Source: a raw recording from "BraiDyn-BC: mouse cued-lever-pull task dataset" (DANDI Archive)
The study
25 water-restricted, head-fixed mice were trained over 15 sessions to pull a lever with the right forelimb within 1 s of a tone and hold it for a water drop, while calcium activity was imaged across the dorsal cortex.

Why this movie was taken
It is one of many recordings in a shared collection linking cortex-wide activity to behaviour during learning; nobody chose it for what it shows. Awake female VGluT1-Cre::Ai162 mouse VG1-GC#127, 215 days old, training day 14. GCaMP6s in excitatory neurons reports population calcium, not single cells, through intact skull. Olfactory bulbs top, visual cortex bottom, left hemisphere left. Left panel: blue-excited fluorescence, fixed contrast. Right panel: blue minus violet dF/F against each pixel's 25th percentile, -6.9% (black) to +28.7% (white); some blood-flow signal remains on vessels. Motion-corrected by the authors; no bleaching correction. Nine raw frames averaged per frame, about 0.3 s each, 0 to 59.4 s; excerpt of a longer session. Spatial scale not recorded. Tones (0.2 s) at 3.9 s (successful pull) and 22.1 s (missed); water at 4.4 s. Longest pulling bout 4.4-14.3 s, licking 4.5-15.2 s; brief bouts of both recur to about 57 s. The animal's body is not shown.

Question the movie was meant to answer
How, if at all, does activity across the dorsal cortex vary with tones, lever pulls, licking, water and body movement?

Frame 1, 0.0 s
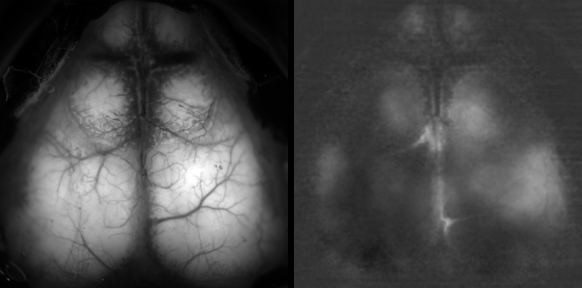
The dorsal cortex is being watched through intact skull: olfactory bulbs in front, then frontal motor areas, somatosensory cortex behind and lateral to them, and visual cortex at the back, the hemispheres parted by the superior sagittal sinus. In excitatory neurons, spiking lets in calcium, which binds GCaMP6s and raises its fluorescence; each pixel pools many cell bodies and their processes, and the sensor's slow decay makes activity linger after firing stops. In trained mice, tone, lever and reward should draw in auditory, motor, somatosensory and orofacial circuits, with the right forelimb served mainly by the left hemisphere.

Nearly 4 s before the first tone, the cortex is already unevenly active. Excitatory populations are moderately raised in both frontal areas, more on the right, and in a broad right lateral territory, probably somatosensory including whisker cortex; its left counterpart is smaller and weaker. Much of the remaining cortex, including visual areas, lies near its own low baseline. A brief lever pull and a lick contact are recorded at 0.1 s, so movement is a likely driver, but the right-sided bias does not suggest simple drive of the right forelimb; accompanying face, whisker or postural movement is a guess. The sharp signal along the midline sinus and its tributary veins is probably residual blood-flow signal, not neuronal firing.

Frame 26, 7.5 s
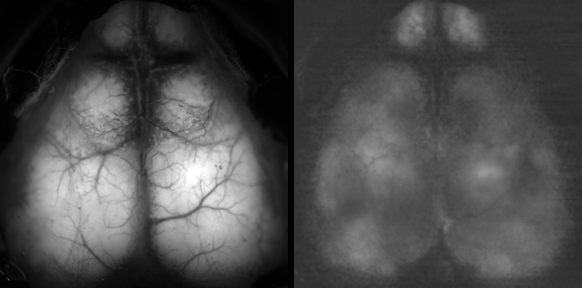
After the tone and rewarded pull, excitatory neurons across the dorsal cortex become active together, most strongly on the left. The opening frontal activity had faded by 1.2 s; it coincided with a brief pull, a lick contact and strong body movement, so it was probably movement-related rather than sustained preparation. Both posterior, probably visual, areas then rise to about 13-16% near 2 s without a task event and subside. Right lateral cortex begins to rise by 3.6 s, and at 3.9 s both lateral territories and, more weakly, medial frontal cortex are active before any lever or lick contact. Because this starts at or before the tone, anticipation or unrecorded movement fits better than a purely auditory response.

By 5.1 s, about 0.7 s after water, left lateral cortex saturates the display and left frontal motor cortex reaches about 19%, with weaker right counterparts and a pair of more medial parietal patches, probably limb or trunk somatosensory cortex. The left bias fits right-forelimb drive and feedback, while the bilateral lateral part probably includes mouth and tongue cortex engaged by licking; tone, pull and reward are too close to separate. By 7.5 s left frontal and lateral signals have lost about 70% although pulling and licking continue, so they track onset more than maintenance; right parietal cortex still holds two thirds of its peak. The olfactory bulbs have meanwhile brightened, perhaps through altered sniffing, though they also fluctuated before the tone.

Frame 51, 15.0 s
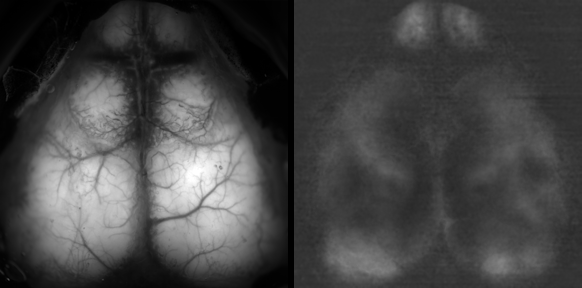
Excitatory populations now take turns in brief regional episodes instead of repeating the large response to the rewarded trial, although pulling lasts to 14.3 s and licking to 15.2 s. Both posterior, probably visual, areas peak near 8 s at about 13%, stay raised to 8.7 s, then fall below baseline by 11.4 s. In between, at 9.9 s, activity favours right somatosensory cortex, and at 12.6 s a weaker, widespread rise peaks in right posterolateral cortex. By 15.0 s most cortex is low again, with the posterior areas raised, more on the left.

The paired parietal patches recur faintly through much of the bout, consistent with limb feedback, but no strong left motor signal is sustained. This supports the idea that onset recruits cortex more than continued movement does. The posterior swings have no matching task event; shifting arousal, visual input or spontaneous activity could drive them. The olfactory bulbs stay raised, dipping at 9.9 s, and are bright when visual cortex is lowest, so they do not simply follow a shared cortical rhythm.

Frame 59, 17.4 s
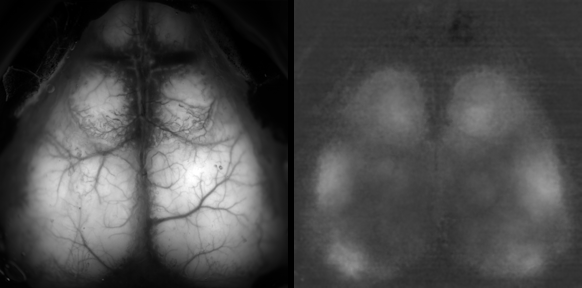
With the long pulling and licking bouts over, excitatory populations switch through distinct, nearly mirror-image patterns. The posterior areas fade while the paired parietal patches rise to a compact peak at about 16.2 s, stronger on the right, then largely subside by 17.1 s. This peak comes nearly 2 s after the long pulling bout ended, which weakens my earlier link to forelimb feedback from that bout; hindlimb or trunk input during a posture change is a better guess.

At 17.1 s, right central somatosensory cortex dips below baseline while posterolateral, probably visual, areas rise again. Within another 0.3 s, both frontal motor areas and both lateral somatosensory territories become active together. No tone or water accompanies this, but a lever pull and licking begin at 17.6 s, so the activity starts around movement onset and may include preparation. Its symmetry argues against right-forelimb drive alone and suits the licking and face or postural movement that would go with it. The olfactory bulbs, raised for most of the bout, fall sharply between 16.5 and 17.1 s, perhaps as sniffing changes, and stay low as frontal cortex rises.

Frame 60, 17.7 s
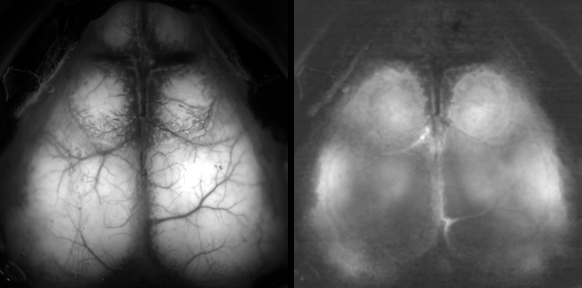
The frontal and lateral co-activation keeps building: within 0.3 s, excitatory neurons in both frontal motor areas and both lateral somatosensory territories double their signal to more than 20%, and the paired parietal patches join in at about 14%. The posterior areas do not share the rise and stand out less, while the olfactory bulbs stay low, so this is a coordinated sensorimotor recruitment rather than a uniform cortical rise. The mouse is now pulling the lever and licking. Near-symmetry suggests that tongue, face or postural movement contributes along with the right-forelimb pull.

The sagittal sinus and its tributary veins brighten abruptly at the same moment. Blood flow driven by local neurons usually lags by about a second, so a sudden change in venous volume or pressure during bodily effort is a better guess. The brain itself stays in register, and edges outside it brighten in proportion to frontal activity, probably because they scatter light from the glowing cortex. The cortical rise is present in the blue-excited signal with little violet change, so neuronal calcium is its likely main source.

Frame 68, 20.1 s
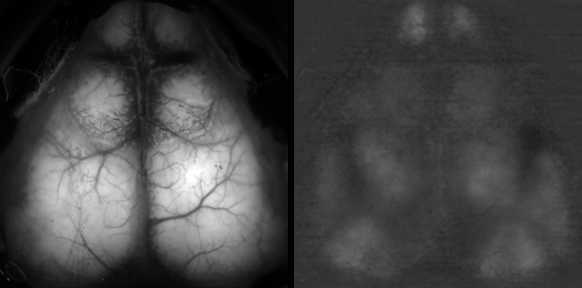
Excitatory populations alternate between two bilateral sensorimotor patterns, then quieten before the second tone. The frontal-lateral activation wanes by 18.0 s as the pull and licks end, and the paired parietal patches take over, dominating by 18.6-18.9 s while the right lateral somatosensory territory drops below baseline. By 19.2 s both frontal and lateral areas are active again, and at 19.5 s they peak at 20-28%, as strong as the first burst, with medial frontal and lateral foci compact and the right lateral focus near saturation. They halve by 19.8 s, and by 20.1 s only weak parietal and posterior activity remains.

The second burst coincides with lick contacts at 19.4-19.7 s but no lever pull, so orofacial movement alone may be enough to engage this pattern. No fresh parietal rise follows it, which fits the patches serving limb or trunk rather than mouth. Local inhibition or loss of ongoing drive might cause the earlier right lateral dip; its reversal within 0.3 s makes slow blood-flow change alone unlikely. Venous signal is faint when the second burst begins and moderate at its peak. The olfactory bulbs recover by 18.6 s and stay raised through these switches, so they are not simply opposed to frontal cortex.

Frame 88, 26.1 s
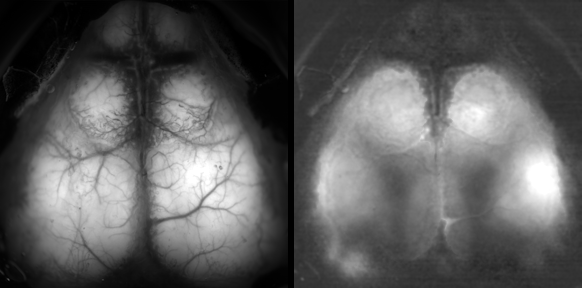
When the second tone arrives, sensorimotor cortex is unusually quiet and shows no large early response. Both lateral territories dip by 20.7 s, and by 21.9 s, just before the tone, lateral, central somatosensory and parietal cortex all reach the display floor. Synaptic drive has probably fallen, with residual blood signal perhaps deepening the dip. Body movement is below average, so a still or disengaged mouse may have contributed to the miss, though one trial cannot show that.

About 1 s after the tone, lateral cortex is raised to about 11% on the right and 6% on the left, without the left-sided surge of the rewarded trial. Licking occurs from 22.9 to 23.7 s without a pull, so the difference suggests the earlier left-biased response depended on pulling or reward more than on tone or licking alone, although brain state differed too. The veins flare here over modest cortical activity, again separating their signal from neuronal firing.

Activity spreads bilaterally, including parietal cortex, by 24.0 s. Frontal and lateral areas then rise briefly at 25.2 s around a lick contact, and surge again from 25.8 s, with right lateral cortex saturated at 26.1 s and parietal patches low. A brief pull and licks occur at 26.0-26.2 s, so movement is a likelier driver than the cue, and the rise begins before contact.

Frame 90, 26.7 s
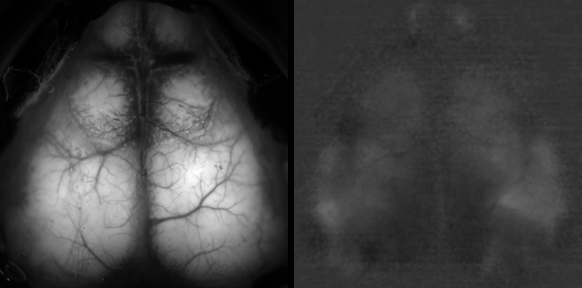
The frontal-lateral surge collapses within 0.6 s, as excitatory drive to both frontal motor areas and both lateral somatosensory territories ends almost together. Signal falls by about half by 26.4 s, and by 26.7 s the frontal areas are only slightly above baseline, so the surge was a brief burst rather than a sustained state, like the brief pull and licks it accompanied. Decline is uneven: the formerly saturated right lateral focus fades, leaving a weak posterior wedge with a smaller left counterpart, perhaps caudal whisker cortex or its border with auditory cortex, where activity stops later or decays from a separate input.

In other transgenic GCaMP6s mice, fluorescence loses half its signal in about 0.36-0.5 s on average, with wide variation between cells (PMC4177405), so a fall this fast implies that firing stopped abruptly, near the limit of what the sensor can follow. Growing blood absorption may steepen it slightly. The veins fade with the cortex, but the burst was as large in blue-excited fluorescence before blood correction, so calcium remains its main source. The olfactory bulbs brighten slightly as cortex quietens, though not consistently enough across the movie to imply a fixed opposition.

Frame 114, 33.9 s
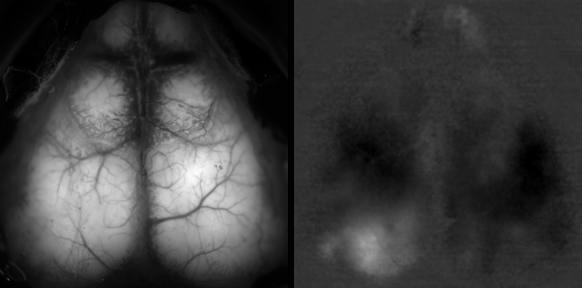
Excitatory populations in posterior, probably visual, cortex stay active together while sensorimotor patterns change around them. Both posterior areas are raised from 27.9 to 32.7 s, whereas the parietal patches rise to about 12% at 27.9-28.2 s around a brief pull without licking, while frontal cortex stays low. This is the clearest case of a pull with parietal but no frontal-lateral activity, and fits a limb role. A moderate frontal-lateral rise begins at 30.0 s with the next pull and licks, and the parietal patches return to a peak near 30.9 s, stronger on the right. The posterior areas outlast both; sustained visual input or arousal is possible.

By 33.9 s the right posterior area has fallen near baseline while the left stays strong, and both somatosensory territories drop well below baseline. One-sided visual input, or activity generated within the left hemisphere, could explain the asymmetry; the somatosensory trough probably reflects lost excitatory drive, perhaps as the body stills.

The bright olfactory bulbs have already fallen below baseline by 29.7 s, before the veins flare at 30.0 s, and recover by 31.2 s. That order favours altered sniffing over the venous change as the cause of the drop.

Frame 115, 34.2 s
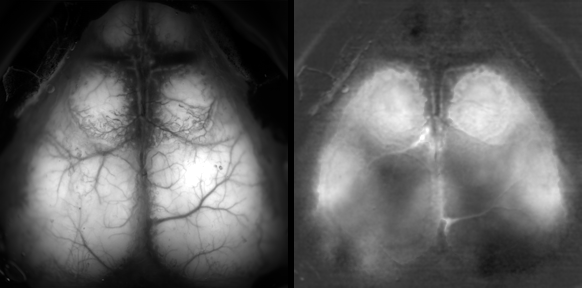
Excitatory populations in both frontal motor areas and both lateral somatosensory territories switch on together within 0.3 s, the lateral pair going straight from a deep trough to about 20%. The left parietal patch rises only weakly while the right reaches about 10%, so the recruitment is graded rather than excluding parietal cortex. Right somatosensory dips also came just before the frontal-lateral rises at 17.4 and 19.2 s. A pull begins at 34.3 s and licking at 34.4 s, so stillness broken by movement could produce this order, as could a silent state rebounding once inhibition lifts. The near-symmetry suggests orofacial or whole-body movement beyond the right-forelimb pull.

The posterior areas do not share the rise: the left loses part of its peak and the right stays near or below baseline. Firing there probably stops or fails to join the movement-related drive. The veins flare, but the burst is at least as large in blue-excited fluorescence before blood correction, and the brain stays in register, so neuronal calcium probably accounts for most of it.

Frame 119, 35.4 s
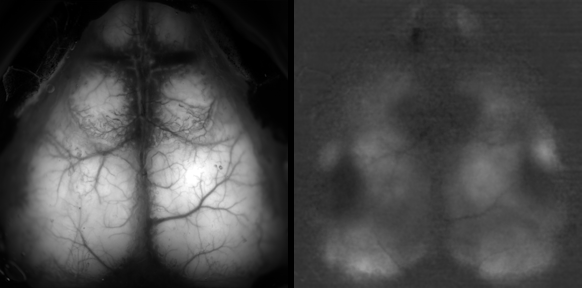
The frontal-lateral burst ends in stages, leaving parietal and then posterior populations as the most active. Both frontal motor and lateral somatosensory areas stay strongly active through 34.5 s and halve by 34.8 s, as the pull and licking come to an end. The right parietal patch, already active at the burst's start, holds about 12-14% through 35.1 s and so becomes distinct as its neighbours fade; the left is weaker. The left posterior area begins recovering at 34.8 s, the right by 35.1 s, and both, probably visual, areas are active by 35.4 s. Parietal activity also outlasted the 17.7 s burst, so limb or trunk feedback that continues beyond the face or tongue component is a plausible cause.

Lateral cortex splits as it quietens: small anterior foci persist, strongest on the right and possibly orofacial, while adjoining somatosensory cortex drops below baseline, deepest on the left. Such local contrast suggests selective loss of drive or local inhibition. The veins fade over the same second, tracking the end of the effort.

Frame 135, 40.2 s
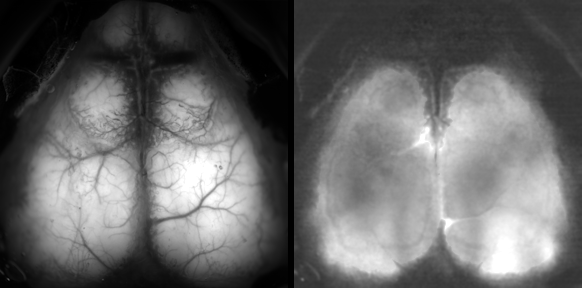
Excitatory populations pass through a midline-centred state and a deep trough, then become active together across the dorsal cortex. By 36.3 s the parietal patches have fallen below baseline while posterior cortex, mainly the right, stays active. Lateral and medial frontal activity, stronger on the left, appears by 36.9 s, and strips beside the midline, probably retrosplenial cortex, emerge. At 37.2 s retrosplenial and medial frontal populations surge together to about 10-12% between suppressed parietal patches, just as a pull and licks begin (37.3-37.4 s). The sinus peaks later, at 37.5 s, and the strips are wider than it, so venous signal adds to but does not explain this state.

Frontal activity fades by 38.4 s, and by 39.3 s the right somatosensory territory sinks to the display floor, the left less deeply, while left visual cortex stays raised. Lost excitatory drive is likely, perhaps deepened by imperfect blood correction.

Activity returns by 39.9 s, and at 40.2 s nearly all cortex is raised, with the right posterior area near saturation and parietal and left somatosensory cortex lowest. A long pull and licking begin at 40.2 s and body movement is well above average, so vigorous movement or arousal is plausible. The veins flare too, but the cortical rise is present before blood correction.

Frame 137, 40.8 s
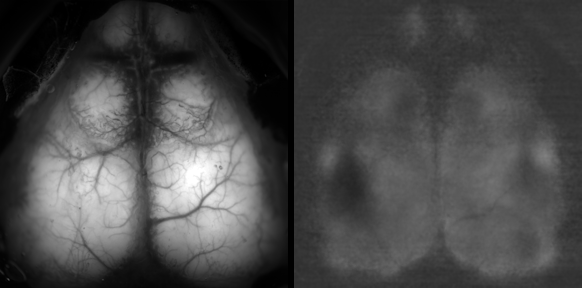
The cortex-wide burst collapses almost as soon as it appears. The signal is roughly halved by 40.5 s, and by 40.8 s most cortex is only modestly above baseline, including the right posterior area that had neared saturation. Halving in 0.3 s is close to the fastest fall GCaMP6s can report, so firing probably stopped abruptly; growing blood absorption, visible as violet dimming over posterior cortex, may steepen it. The licks end at 40.6 s while the pull continues, so the global part fits the start of a bodily effort, or brief arousal, better than its maintenance. The sinus flare also fades, though it has not fully gone, and the bulbs recover slightly.

What remains is regional. Small lateral foci in both hemispheres, stronger on the right, emerge as their surroundings fade and hold their signal through 40.8 s, while neighbouring somatosensory cortex dips, on the left to just below baseline and more weakly on the right. The same split followed the 34 s burst, so lateral, possibly orofacial, populations may keep their drive while adjoining, perhaps whisker, cortex loses its own or is locally inhibited.

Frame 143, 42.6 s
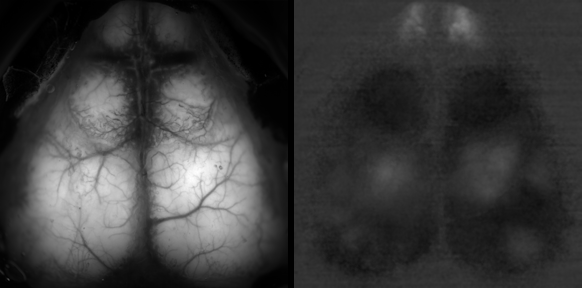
Excitatory drive persists in, and briefly grows within, the paired parietal populations as the rest of the burst collapses. Both stand out by 41.1 s and peak at 41.4 s at 10-12%, the right stronger, as the lateral foci fade. Frontal motor cortex sinks below baseline, and the somatosensory dip shifts from left to right. Lever pulling continues to 42.1 s while lick contacts ended at 40.6 s, so the patches are active during a pull without licking; this supports a limb or trunk role, though network switching remains possible.

The patches lose half their signal in roughly 0.8 s, a pace within the range expected of GCaMP6s after firing falls, with only faint venous signal, so this response is convincingly neuronal. The left patch shrinks toward its posteromedial part, perhaps because hindlimb or trunk activity outlasts forelimb activity.

Posterior cortex does not take over as it did at 35.4 s: by 42.6 s most is below baseline, with a small right focus. The olfactory bulbs climb until 42.3 s, then slip back, perhaps with changing sniffing.

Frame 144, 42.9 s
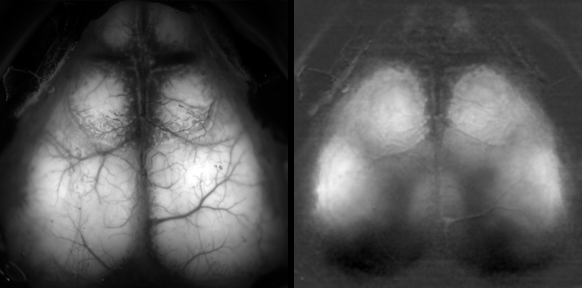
Excitatory populations in both frontal motor areas and both lateral somatosensory territories switch on together within 0.3 s, as the parietal patches give way. The frontal areas rise from below baseline, while lateral cortex rises from only a shallow low, so a deep somatosensory trough is not required before such a burst. Left lateral cortex is strongest, at about 25%. No tone, lever pull or lick contact is recorded now, and body movement is near average, so this pattern does not depend on a detected task action; unrecorded face or whisker movement, preparation or spontaneous synchrony could drive it.

Strips beside the midline, probably retrosplenial cortex, rise modestly, whereas posterior, probably visual, cortex sinks further below baseline and loses its small right focus. This opposition could reflect lost drive or inhibition of visual cortex during the burst. The bulbs dim, but the veins are nearly silent, the violet-excited signal barely changes and the brain stays in register, so blood flow or displacement explains little of the contrast.

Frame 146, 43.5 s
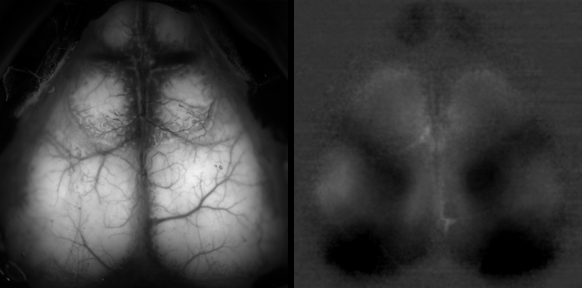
The frontal-lateral burst ends within 0.6 s, and excitatory drive is not handed to the parietal populations this time, at least not yet. Frontal motor and lateral somatosensory areas weaken together at 43.2 s and are only slightly above baseline by 43.5 s, with the left lateral focus strongest. The parietal patches instead sink below baseline, most deeply on the right, within bands of suppression running toward anterolateral somatosensory cortex. Parietal activity accompanied the earlier bursts at 30, 34 and 40 s, each with a recorded pull; this burst has none, which fits the patches reporting limb or trunk use. The strips beside the midline, probably retrosplenial, keep a faint signal.

Posterior, probably visual, cortex falls to the bottom of the display. Blood accumulating there should dim violet-excited light too, but that signal does not fall, so lost excitatory drive or active inhibition is the more likely cause. The olfactory bulbs also drop below baseline late, consistent with reduced sniffing. The burst falls close to the limit of GCaMP6s decay, so its firing probably ended abruptly.

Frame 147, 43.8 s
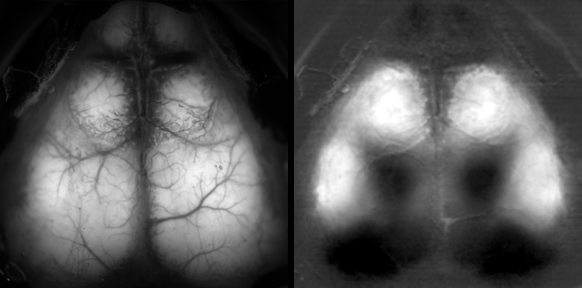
Excitatory populations in both frontal motor areas and both lateral somatosensory territories fire up together again, about 0.9 s after the previous burst began. Within 0.3 s they go from slightly above baseline to near the top of the display, saturating in the frontal centres, the strongest frontal response so far. No tone, water, lever pull or lick contact is recorded; unseen face or whisker movement, preparation or internally generated synchrony could drive it. Large brief synchronous events also occur as aberrant discharges in some GCaMP6 mouse lines (PMC5604087), a possibility this movie cannot exclude.

The parietal patches stay below baseline, deepest on the right, so the earlier parietal activity has given way to a repeat of the burst. Posterior, probably visual, cortex also stays at the display floor. Continued lack of drive or active inhibition could hold both regions down while their neighbours fire.

These low regions, frontal vessels showing as darker lines rather than flaring, and a rise as large before blood correction argue against a uniform artefact and for a substantial neuronal contribution. Edges outside the brain brighten with the burst, probably with light scattered from the cortex.

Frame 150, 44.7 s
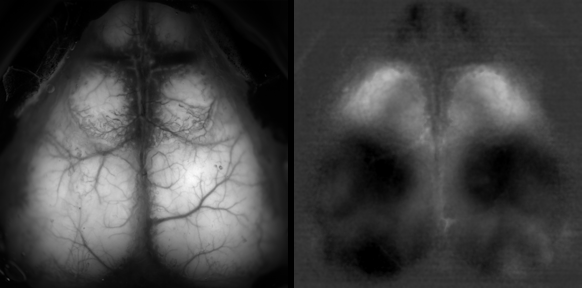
The frontal-lateral burst breaks apart, leaving excitatory drive concentrated in the anterolateral frontal cortex of both hemispheres. Frontal and lateral signals fall steeply together by 44.1 s. By 44.4 s, however, anterolateral frontal populations brighten again into paired crescents, peaking near 19%, while the medial frontal areas keep fading, and the crescents remain strong at 44.7 s. The venous signal is weak, so this looks neuronal. In other mouse work, anterolateral motor cortex holds activity that supports a plan to lick (PMC8285666); no lick contact is recorded yet, so licking preparation or an incomplete orofacial action is possible, though the mouth is unseen.

Lateral somatosensory cortex sinks below baseline, merging with the deepening parietal troughs, so again no parietal activation follows so far. Lost drive or local inhibition could contribute. Posterior, probably visual, cortex recovers unevenly: the right reaches about baseline while a left focus stays at the floor. The olfactory bulbs remain low, perhaps because sniffing is still reduced.

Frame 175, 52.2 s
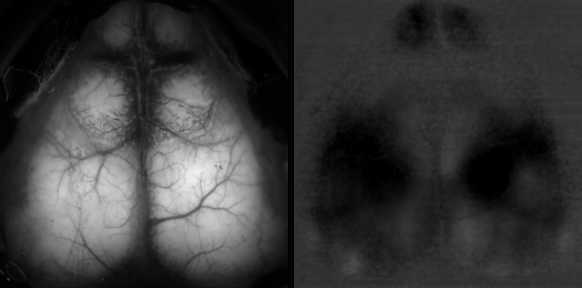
Excitatory populations pass from the anterolateral frontal burst through several regional states into a somatosensory trough. Pulling and licking begin at 45.0 s, about half a second after the frontal crescents peaked, which supports preparation for orofacial or forelimb action. As the crescents fade, the parietal patches recover from their trough to about 6-8% by 45.9-46.2 s, during the pull, so limb feedback fits better than a delayed handover from the earlier bursts.

Posterior, probably visual, cortex becomes one-sided: the left is bright at 47.1 s, whereas the right dominates at 49.8 s, suggesting local or one-sided input rather than shared arousal. At 48.9-49.2 s retrosplenial strips and medial frontal cortex rise together to about 10-12% between low parietal patches, again just as a pull and licks begin. The sinus flares strongly, but peaks after the strips and is narrower.

Lateral and medial frontal cortex activate from 50.7 s, the right first, and peak on both sides at 51.3 s, at about 20% and 13%. The foci match the lateral territories of earlier bursts, so this is probably another frontal-lateral burst, without tone, pull or lick. The midline veins are dark. The olfactory bulbs are bright as it builds and fall as it ends. By 52.2 s somatosensory cortex is deeply low, especially right parietal.

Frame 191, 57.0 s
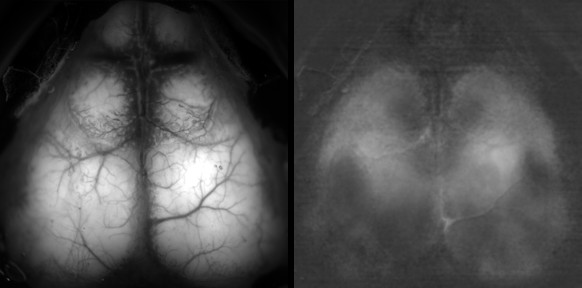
Excitatory populations twice switch from a parietal-somatosensory trough to broad sensorimotor activity, and each time frontal cortex leads parietal cortex. Anterolateral frontal crescents emerge at 52.5 s over the deep trough and reach about 10% at 52.8 s, as a pull and licks begin at 52.7 s, while the parietal patches are only near baseline. The patches then rise to 6% at 53.1 s and 9% at 53.4 s. With the veins dark by 53.7 s, this looks substantially neuronal. Preparation or drive of tongue and forelimb followed by limb feedback is a plausible reading.

By 54.6 s far lateral cortex holds weak activity, more on the right. At 55.5 s the parietal patches and posterior, probably visual, cortex are low, while strips beside the midline, probably retrosplenial, are slightly raised. The veins flare at 56.1 s over still-suppressed parietal cortex, so blood signal does not simply mirror local firing.

A pull and licks begin again at 56.2-56.3 s. Frontal cortex reaches 9% at 56.4 s with parietal cortex near 3%, and by 57.0 s the parietal patches have risen to 11-12%, the strongest sensorimotor activity. Parietal recruitment therefore follows frontal recruitment by about 0.6 s in both bouts.

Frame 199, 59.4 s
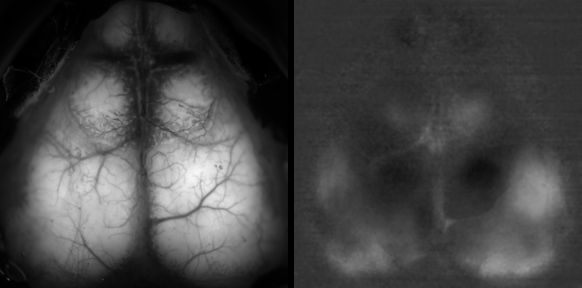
Excitatory activity moves from sensorimotor cortex to a posterior, lateral and medial frontal set of areas. The sensorimotor rise, parietal patches included, peaks at about 57.3 s during the pull and then fades over about a second as pulling ends at 57.6 s. Licking had already stopped at 57.0 s, so the lasting parietal signal fits limb or trunk feedback better than tongue movement, and its decline is slow enough for GCaMP6s decay after firing falls.

Posterior, probably visual, areas strengthen by 58.5 s, the left first. By 59.1 s lateral cortex and medial frontal cortex join, both stronger on the right, while the parietal patches sink to a shallow trough still deepening at 59.4 s. The lateral foci overlap the territories active in earlier bursts, but posterior cortex is now active as well, so this is a different combination; the retrosplenial strips stay near baseline. Self-generated whisker or face movement, visual input or internal switching could drive it. The midline strip may be partly venous.

The bulbs brighten until 58.5 s, then fall back to about baseline without a sensorimotor burst, so such falls need not accompany one. No tone, water, pull or lick is recorded during this last shift, so cortical patterns keep changing without a detected task event.

